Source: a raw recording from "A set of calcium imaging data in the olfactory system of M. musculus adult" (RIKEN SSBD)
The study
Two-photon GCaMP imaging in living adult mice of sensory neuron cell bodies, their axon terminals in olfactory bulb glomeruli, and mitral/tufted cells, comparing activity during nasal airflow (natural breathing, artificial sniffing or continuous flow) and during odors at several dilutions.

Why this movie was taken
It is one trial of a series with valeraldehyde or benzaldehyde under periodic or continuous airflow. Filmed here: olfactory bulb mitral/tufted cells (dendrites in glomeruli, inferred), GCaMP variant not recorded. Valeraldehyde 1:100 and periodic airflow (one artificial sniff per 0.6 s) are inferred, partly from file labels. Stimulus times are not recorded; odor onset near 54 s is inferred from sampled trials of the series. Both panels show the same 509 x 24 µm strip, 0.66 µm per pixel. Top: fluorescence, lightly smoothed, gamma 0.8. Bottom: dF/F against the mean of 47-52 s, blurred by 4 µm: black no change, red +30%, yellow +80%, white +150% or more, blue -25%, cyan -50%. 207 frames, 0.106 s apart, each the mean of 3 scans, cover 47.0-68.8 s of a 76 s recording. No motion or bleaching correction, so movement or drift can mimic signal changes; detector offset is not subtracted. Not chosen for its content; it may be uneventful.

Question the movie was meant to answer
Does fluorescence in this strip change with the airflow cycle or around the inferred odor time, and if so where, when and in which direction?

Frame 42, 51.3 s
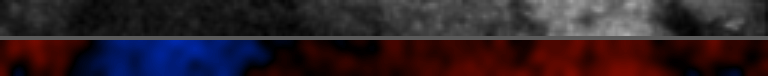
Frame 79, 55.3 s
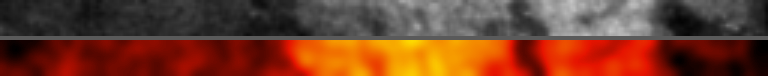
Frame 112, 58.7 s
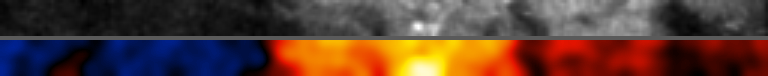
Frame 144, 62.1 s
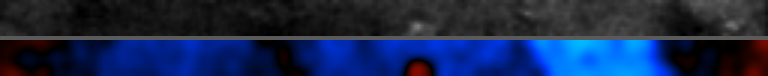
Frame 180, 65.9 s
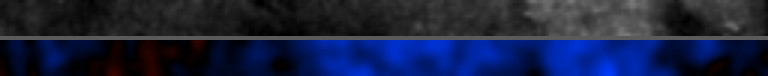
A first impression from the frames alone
A fourth territory responds strongly to about two sniffs, then fades, and still ripples while its neighbour is suppressed. Seen: a sharply outlined cap reaches roughly +50% near 55.0 s and again at 55.7 s, but is only weakly positive at 56.3, 56.9 and 58.1 s while the broad domain still bursts. After odor the same cap is negative at 61.3 and 61.9 s, near baseline at 62.1 s and negative again at 62.6 s, while the brightest domain stays uniformly low. The notes treated this tissue as weak or near baseline. Inference: it may be a separate glomerulus with fast adaptation, or one inhibited by its neighbours, whose airflow drive survives odor offset.

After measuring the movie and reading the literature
Cap domain fires every sniff; fading was aliasing
A small patch of mouse olfactory bulb at the strip's edge responds to valeraldehyde on all ten artificial sniffs, most on the first two; its seeming fade came mostly from looking at frames about one sniff apart, and for about two seconds after odor it keeps more of its airflow rhythm than its bright neighbour, as two other domains also do.

The untestable parts come first. Without stimulus records, anatomy or manipulation, neither adaptation, nor a mechanical origin of the airflow rhythm, nor inhibition by neighbours can be established here. What can be measured contradicts the headline.

The cap is a sharply bounded domain cut off by the strip edge. The first reader saw it respond near 55.0 and 55.7 s and then look weak. On every frame it bursts on 10 of 10 odor sniffs, and does so again in the one replicate trial. The still frames were about one sniff apart and from 56.3 s fell on the falling flank or trough. The genuine remainder is modest: the first two bursts average 1.11 and later ones 0.74. The brightest and broad domains also decline, less steeply, so adaptation or an odor-delivery overshoot could each contribute.

The second half of the claim holds in a narrower form. Just after odor the cap keeps 56% of its airflow ripple and the brightest domain 17%; the replicate gives 61% and 18%, and benzaldehyde 129% and 20%, so 3 of 3 periodic movies agree. But the cap is not exceptional: the far-left domain keeps 80-99%, and the left domain 55-65% in the valeraldehyde movies. The brightest and broad domains are the ones most silenced there. In valeraldehyde the contrast is gone within about two seconds, and it narrows when each ripple is scaled to current fluorescence (0.68 against 0.40). 'Negative, near zero, negative' at 61.3, 62.1 and 62.6 s is the sniff rhythm sampled at different phases on a mild undershoot.

The ripple is not motion or borrowed light: the dark gap hardly ripples, bleed-through from the brightest domain is at most about a tenth, and the ripple is absent in 3 of 3 continuous-airflow movies. Averaging three scans per frame and blurring could soften it but not create it.

The cap has its own tuning. Benzaldehyde lowers it in 2 of 2 movies. Valeraldehyde raises it in 2 of 2 periodic movies but leaves its mean near zero in 2 of 2 continuous ones, apart from small early bursts. A second, airflow-derived drive or zone-specific odor delivery would both explain this.

The simplest account is a separate airflow-sensitive domain with different tuning and a shallower undershoot. Per-sniff decline (PMC3610170), airflow-driven mitral/tufted activity (PMC3027679) and neighbouring excited and suppressed glomeruli (PMC11908152) are in print. The source paper could not be read. One field was examined; nothing wider is claimed.

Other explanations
1. Stroboscopic choice of still frames made the fade: shown for the near-silence, about 97%; does not explain the real drop from 1.11 to 0.74.
2. Bleed-through from brightest: under 5% as main cause. For: r 0.90. Against: slope about 0.10 at most in Val/continuous, opposite sign in Bz, gap ripple 0.002.
3. Motion: under 3% (no ripple in continuous flow).
4. Ratio effect: a domain driven to low F shows a small ripple through indicator nonlinearity or display floor. About 40% as contributor; scaling by current F narrows but does not remove the contrast (0.68/0.40, 0.73/0.43, Bz 1.10/0.33; adding a 0.03 offset changes little).
5. Odor-delivery overshoot for the first bursts: about 40% as contributor; brightest and broad show it as well. Not testable without a stimulus record.
6. Zone-specific odor delivery rather than flow-by-odor interaction for the weak Val/continuous cap response: about 50%; similar brightest bursts in both argue only against a general loss.

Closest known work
Nearest opened: PMC3610170, GCaMP2 in mitral/tufted glomeruli: sniff-triggered responses decline with sniff number. Same: habituating per-sniff response. Differs: natural breathing; I saw no per-domain ripple after odor in the passages read.
PMC3027679 (opened), rat M/T units with imposed airflow: clean flow affects 27% of cells, many becoming synchronised; flow rate changes odor responses; continuous flow gave no slow LFP rhythm. Same: flow-locked activity only with periodic flow. Differs: units, not glomerular domains.
PMC13116878 (opened by passages): summarises Iwata 2017 as airflow responses in about 50% of OSN and 80% of M/T glomeruli. Same: glomerulus-specific airflow drive.
PMC11908152 (opened by passages): excited and suppressed M/T glomeruli in one field, explained by intra- and interglomerular inhibition. Differs: concentration series, no flow control.
PMC8474650 (opened by passages): heterogeneous M/T glomerular adaptation over repeated presentations, not sniffs.
Abstracts only: PMC5179112, PMC7378796, PMC6306510, PMC6325545.
Left as new: only this particular field's combination of odor sign and post-odor ripple.

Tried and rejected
Near-silence after two sniffs: rejected. Cap as the sole domain with post-odor ripple: rejected, far-left and left keep it. Motion: rejected (a first attempt in a check failed on a function argument). Bleed-through as main cause: rejected. 158 as a duplicate of 159: rejected (mean pixel difference 15.7). Sinusoid fits at 0.619 s used a slightly wrong period; replaced by fitted periods near 0.60 s. Cap outline: tight and large versions agree. Halves: same sign, right weaker. Cap-brightest lag +29/+27 ms in Val is below one frame and not pressed. Processing: each frame averages 3 scans, which lowers peaks but cannot create a 0.6 s rhythm confined to periodic flow; the 4 um blur affects only the dF/F panel, and the gray panel (lightly smoothed) gives the same time course; the excerpt ends at 68.8 s, so full recovery is unseen.

